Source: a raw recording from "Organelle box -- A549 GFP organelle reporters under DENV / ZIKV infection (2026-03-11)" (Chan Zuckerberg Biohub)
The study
Live A549 human lung adenocarcinoma cells, each well carrying one GFP-tagged organelle marker, were imaged in 3D every 6 h on a spinning-disk confocal, in two uninfected wells, one Dengue-virus well and one Zika-virus well. The collection lets one marker be compared across these conditions; nobody chose this field for what it shows, and it may be uneventful.

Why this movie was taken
It is an uninfected control field (well A4). Left panel: GFP-tagged RPL36, a ribosome marker, as a maximum projection that may not span the cells' whole depth, reduced in size, gamma 0.7; the brightest parts can saturate. Right panel: label-free phase of the same field, one plane. There are only 4 frames, at 0, 6, 12 and 18 h after the first; filming began a few hours after virus was added to the infected wells. Scale 0.353 µm per pixel. Contrast is fixed across this marker's movies; bleaching, drift and focus are uncorrected. Cells can move, divide or detach unseen between frames. Fields of one well may overlap and are not independent replicates.

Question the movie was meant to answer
Without virus, how do the RPL36 signal's distribution and brightness, and the cells' shape, number and position, compare across the four time points?

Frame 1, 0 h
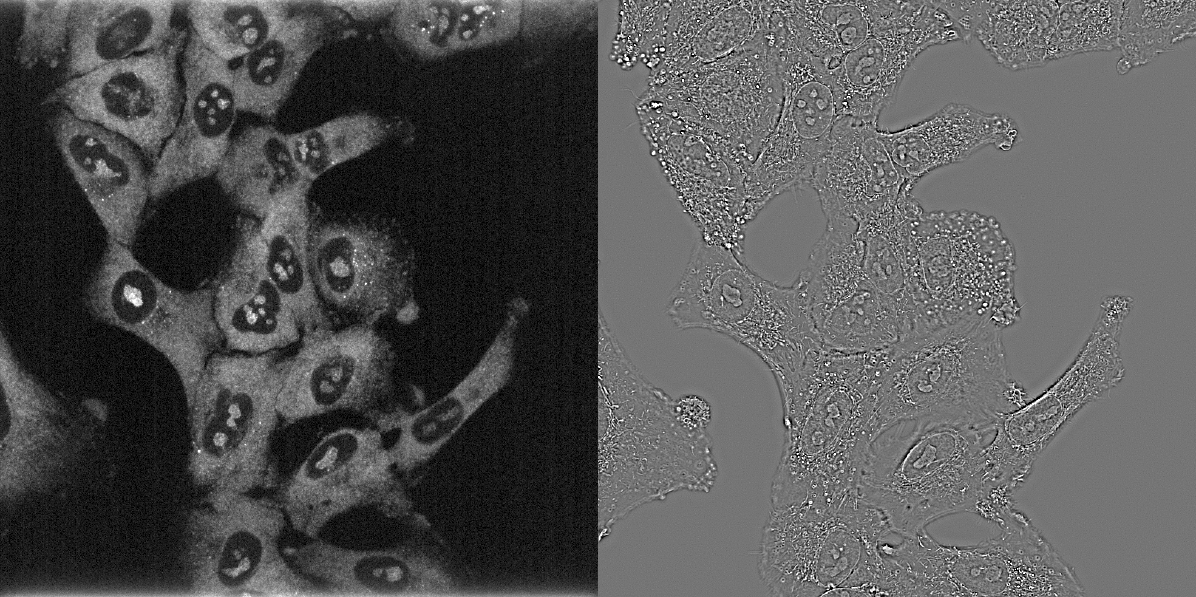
These A549 cells are running the ribosome supply line that sustains growth, and GFP-RPL36 marks both its ends. RPL36 is a protein of the large (60S) ribosomal subunit. From other work, such proteins are made in the cytoplasm, imported into the nucleus and built onto new rRNA in nucleoli, before 60S particles are exported to the translating pool, while unassembled surplus is degraded in the nucleoplasm (PMC1885954, on RPL27). The marker fits that cycle here: nucleoli are generally brightest, the cytoplasm is filled with a diffuse ribosomal signal too dense to resolve, and the nucleoplasm is dark, as expected if little RPL36 accumulates there. Brightness reports tagged protein, not translation rate.

About twenty-one nuclei lie in a subconfluent, branching epithelial sheet with open substrate to spread into. Most cells are flat and polygonal, some at the edge are elongated, and none is clearly rounded for mitosis. Nucleoli range from one large body to four or five small ones, also visible in phase; this probably reflects differing fusion or time since division. Two full-sized upper-left nuclei are exceptions: one holds only dim, broken threads of RPL36 and the other almost no nucleolar signal. They may be dismantling nucleoli before division, since mammalian nucleoli disassemble as mitosis begins (PMC3347620), though focal depth could also hide them. Bright puncta sit beside the nucleus in one free-edge cell and around nuclei at the upper border, perhaps lysosomes or tag aggregates.

With no virus, this field sets the baseline: how far growth, migration and culture time alone alter ribosome distribution over 18 h.

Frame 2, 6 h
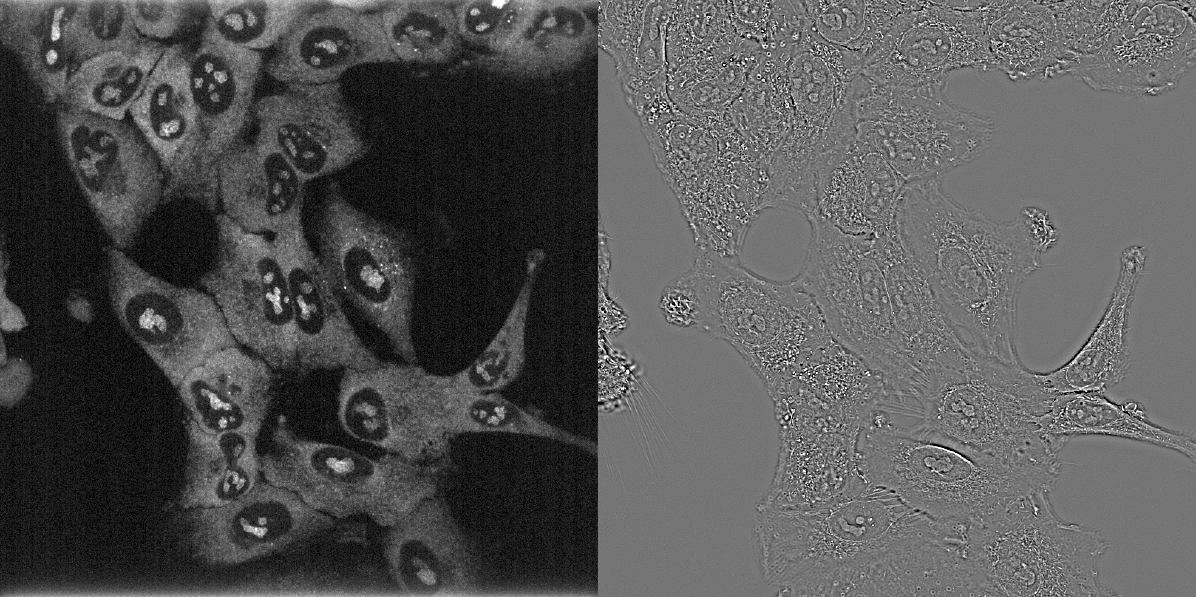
The sheet keeps its ribosome supply pattern while some of its cells appear to be dividing and others spread: nucleoli stay bright, nucleoplasm dark and cytoplasm diffuse. At the left edge the large spread cell has been replaced by a rounded, granular one, about 18 µm tall, with thin fibres fanning over the substrate the spread cell had covered. Its RPL36 signal is nearly uniform, with no dark nucleus or nucleolus in view. That is what a mitotic cell with a dismantled nucleus would show, but cells losing adhesion round up and leave such fibres too (PMC10165398), and the cell is cut by the field edge.

Cell number has probably risen. Two small, multi-nucleolar nuclei now occupy the place of the single elongated right-edge cell, and two nuclei lie where the lower-left large nucleus was. Two cells with compact nucleoli also lie near the upper-left nucleus that had only dim threads, consistent with it having divided. Immigration between frames is possible for each. One lower-left nucleus is dumbbell-shaped, its lobes joined by a thin neck, perhaps squeezed or missegregated. More cells also line the upper border.

The elongated upper edge cell has broadened into a flat polygon, and the punctate cell has become a tapered diamond. Its puncta persist beside the nucleus, favouring a lasting compartment over noise. Slightly dimmer cytoplasm may reflect thinning, bleaching or focus rather than ribosome loss.

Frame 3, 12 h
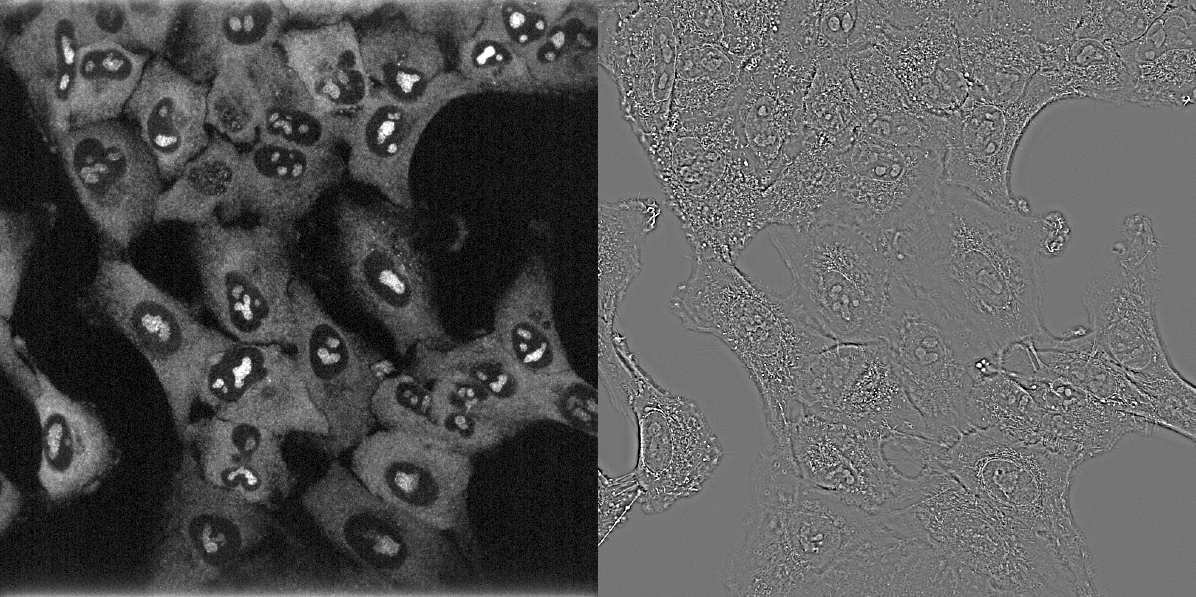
The uninfected sheet goes on growing, and some cells now look freshly divided. In the upper sheet, where one nucleus held several rounded nucleoli, two small nuclei carry only fine, dim RPL36 spots in a less dark nucleoplasm. They are probably early-G1 daughters rebuilding nucleoli, since in other cells nucleoli disassemble at mitosis and re-form from small bodies in the daughter nuclei (PMC3347620). Division itself fell between frames, and a difference in focal depth could also dim them. Small multi-nucleolar nuclei also crowd the right-hand branch, from division or arrival.

Migration continues: the two closely apposed central nuclei have separated into distinct cells and the upper sheet has advanced into its open bay. A spread cell with one compact nucleolus now lies along the left edge; it may have entered, or be the rounded cell or a daughter of it flattened again.

The dumbbell nucleus now appears as two bodies, a round one and a bent one, with only a small dark fragment between them instead of a neck. Either the lobes have parted, as after a faulty division, or the link lies out of view. A budded nucleus in the upper sheet and the lobed one at the upper left show that misshapen nuclei are not confined to one cell here. The punctate cell's spots have faded, weakening the lasting-compartment reading. Elsewhere the nucleolar and cytoplasmic pattern is unchanged.

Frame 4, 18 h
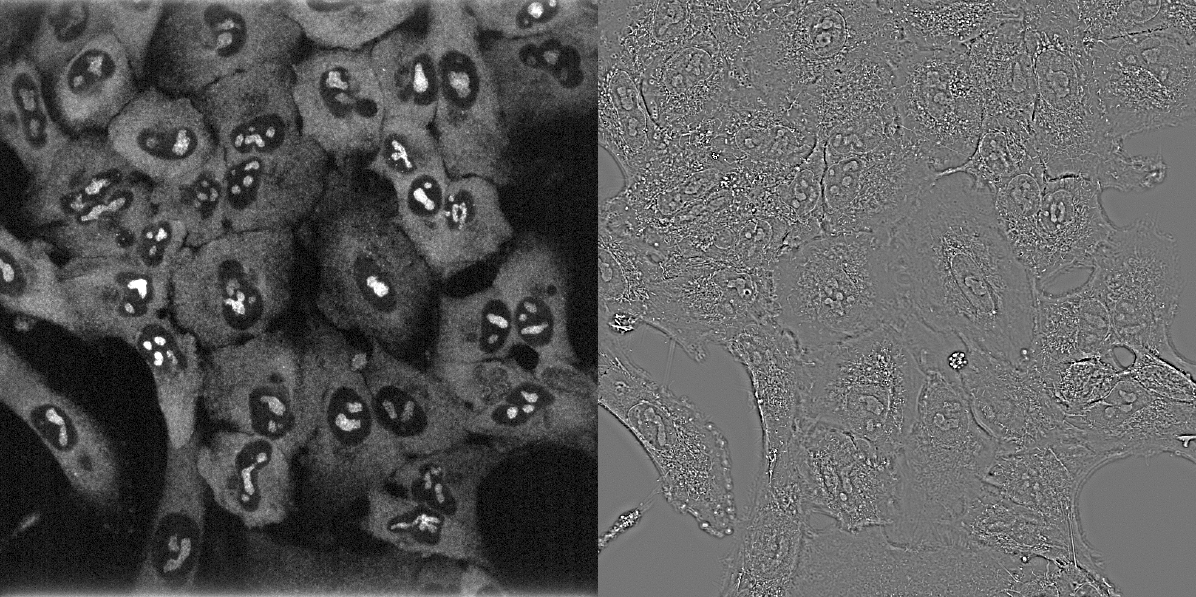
The uninfected cells finish the interval as a fuller sheet that still makes ribosomes and is probably still dividing. RPL36 remains nucleolar and diffusely cytoplasmic without clear overall dimming, giving no sign of a time-driven loss. A new pair stands out in the right branch: two contracted, granular cells flank another nucleus, and each has a faint nucleus with fine, dim RPL36 spots and nucleoplasm nearly as bright as cytoplasm. They are probably early-G1 daughters of a division in the last few hours. Two small nuclei near where the earlier dim, finely spotted pair lay now have distinct rounded nucleoli. If they are the same cells, they have probably rebuilt nucleoli in G1, supporting the earlier reading.

The sheet has closed much of its upper-right bay, where three nuclei now cluster, and nuclei have risen to about thirty-seven from twenty-one, through division, entry or both. Just above the spotted pair, two nuclei side by side could be daughters, neighbours or one binucleate cell.

The large central cell keeps its single bright nucleolus, while its thinly spread cytoplasm stays dim. Where the two parted bodies of the dumbbell nucleus lay, an elongated nucleus holds one continuous nucleolus; if it is the same cell, its lobes stayed connected out of view, which favours reversible deformation, but replacement is possible. One nucleus in the upper-right cluster has a ring-shaped nucleolus, and budded and lobed nuclei remain in the upper sheet, so unusual nuclear and nucleolar forms occur without virus.

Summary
RPL36 is a 60S ribosomal protein. From other work, such proteins are imported into nuclei, assembled onto rRNA in nucleoli and exported in 60S subunits (PMC1885954). GFP-RPL36 fits that cycle throughout, with bright nucleoli, dark nucleoplasm and diffuse cytoplasm. At 0 h, twenty-one nuclei sat in a branching, subconfluent sheet with large gaps, two of them with dissolved-looking nucleoli. By 6 h, the upper edge cells had spread, the long right-edge cell's place held two small nuclei, probably daughters, and a left-edge cell had rounded up on retraction fibres with no nucleus in view, a possible mitosis. At 12 h, two neighbouring nuclei carried only fine, dim nucleolar spots, as expected of early G1. At 18 h, small nuclei near that place had distinct nucleoli, consistent with recovery, while a second finely spotted pair had appeared in the right branch. Migration and growth meanwhile filled the central gaps and much of the upper-right bay. No chromosomes or cleavage were seen, so division is inferred. The system behaved like a growing epithelial culture that kept its ribosome production pattern while its cells divided and rearranged.

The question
Mostly answered for this field. All four frames show the same RPL36 distribution, apart from a few cells whose nucleoli look dissolved or newly forming. Typical cytoplasmic brightness falls by about a tenth of the display grey level from 0 to 6 h and then holds; three other uninfected fields also dim slightly by 6 h, so imaging or spreading is a likelier cause than ribosome loss in particular cells. It differs more between neighbouring cells than between times. Nucleoli brighten over 18 h here, some reaching saturation, but the other uninfected fields show no such rise, so focus or cell mix may explain it. Cells change from elongated or widely spread edge forms to more closely packed polygons, though elongated cells remain. Nuclei number about 21, 26, 33 and 37, and cells cover about 45, 50, 60 and 74% of the field, with division and entry not separable. Most cells shift or are replaced, while the large central cell stays nearly in place. Six-hour gaps make most identities uncertain, and one field cannot represent the well.

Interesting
1. The large central cell, probably the same one throughout, loses nearly all its bright puncta and dims in its cytoplasm while its nucleolus brightens. Thin spreading could explain the dimming, as could fewer cytoplasmic ribosomes or uneven tag expression. Another uninfected field has cells with strong puncta at all four times, so such puncta need neither virus nor short culture. Confidence is moderate for the change, low for the cause. Test: measure volume-integrated GFP in full z-stacks, with rRNA staining.

2. The dumbbell nucleus at 6 h looks like two bodies at 12 h and one elongated nucleus at 18 h. Crowding may deform a nucleus reversibly, with its neck out of view at 12 h, or a missegregated nucleus may have been replaced. Other lobed or budded nuclei occur in this field, so misshapen nuclei are part of the uninfected baseline. Confidence is low for the cause because identity is uncertain. Test: image every 5 minutes with histone and lamin markers.

3. Finely spotted pairs at 12 and 18 h, and the recovery near the first, suggest that nucleolar RPL36 is rebuilt within about 6 h of division, so cell-cycle stage could mimic a viral nucleolar effect. Confidence is moderate. Test: time recovery from anaphase with a cell-cycle reporter, then compare stage-matched infected cells.

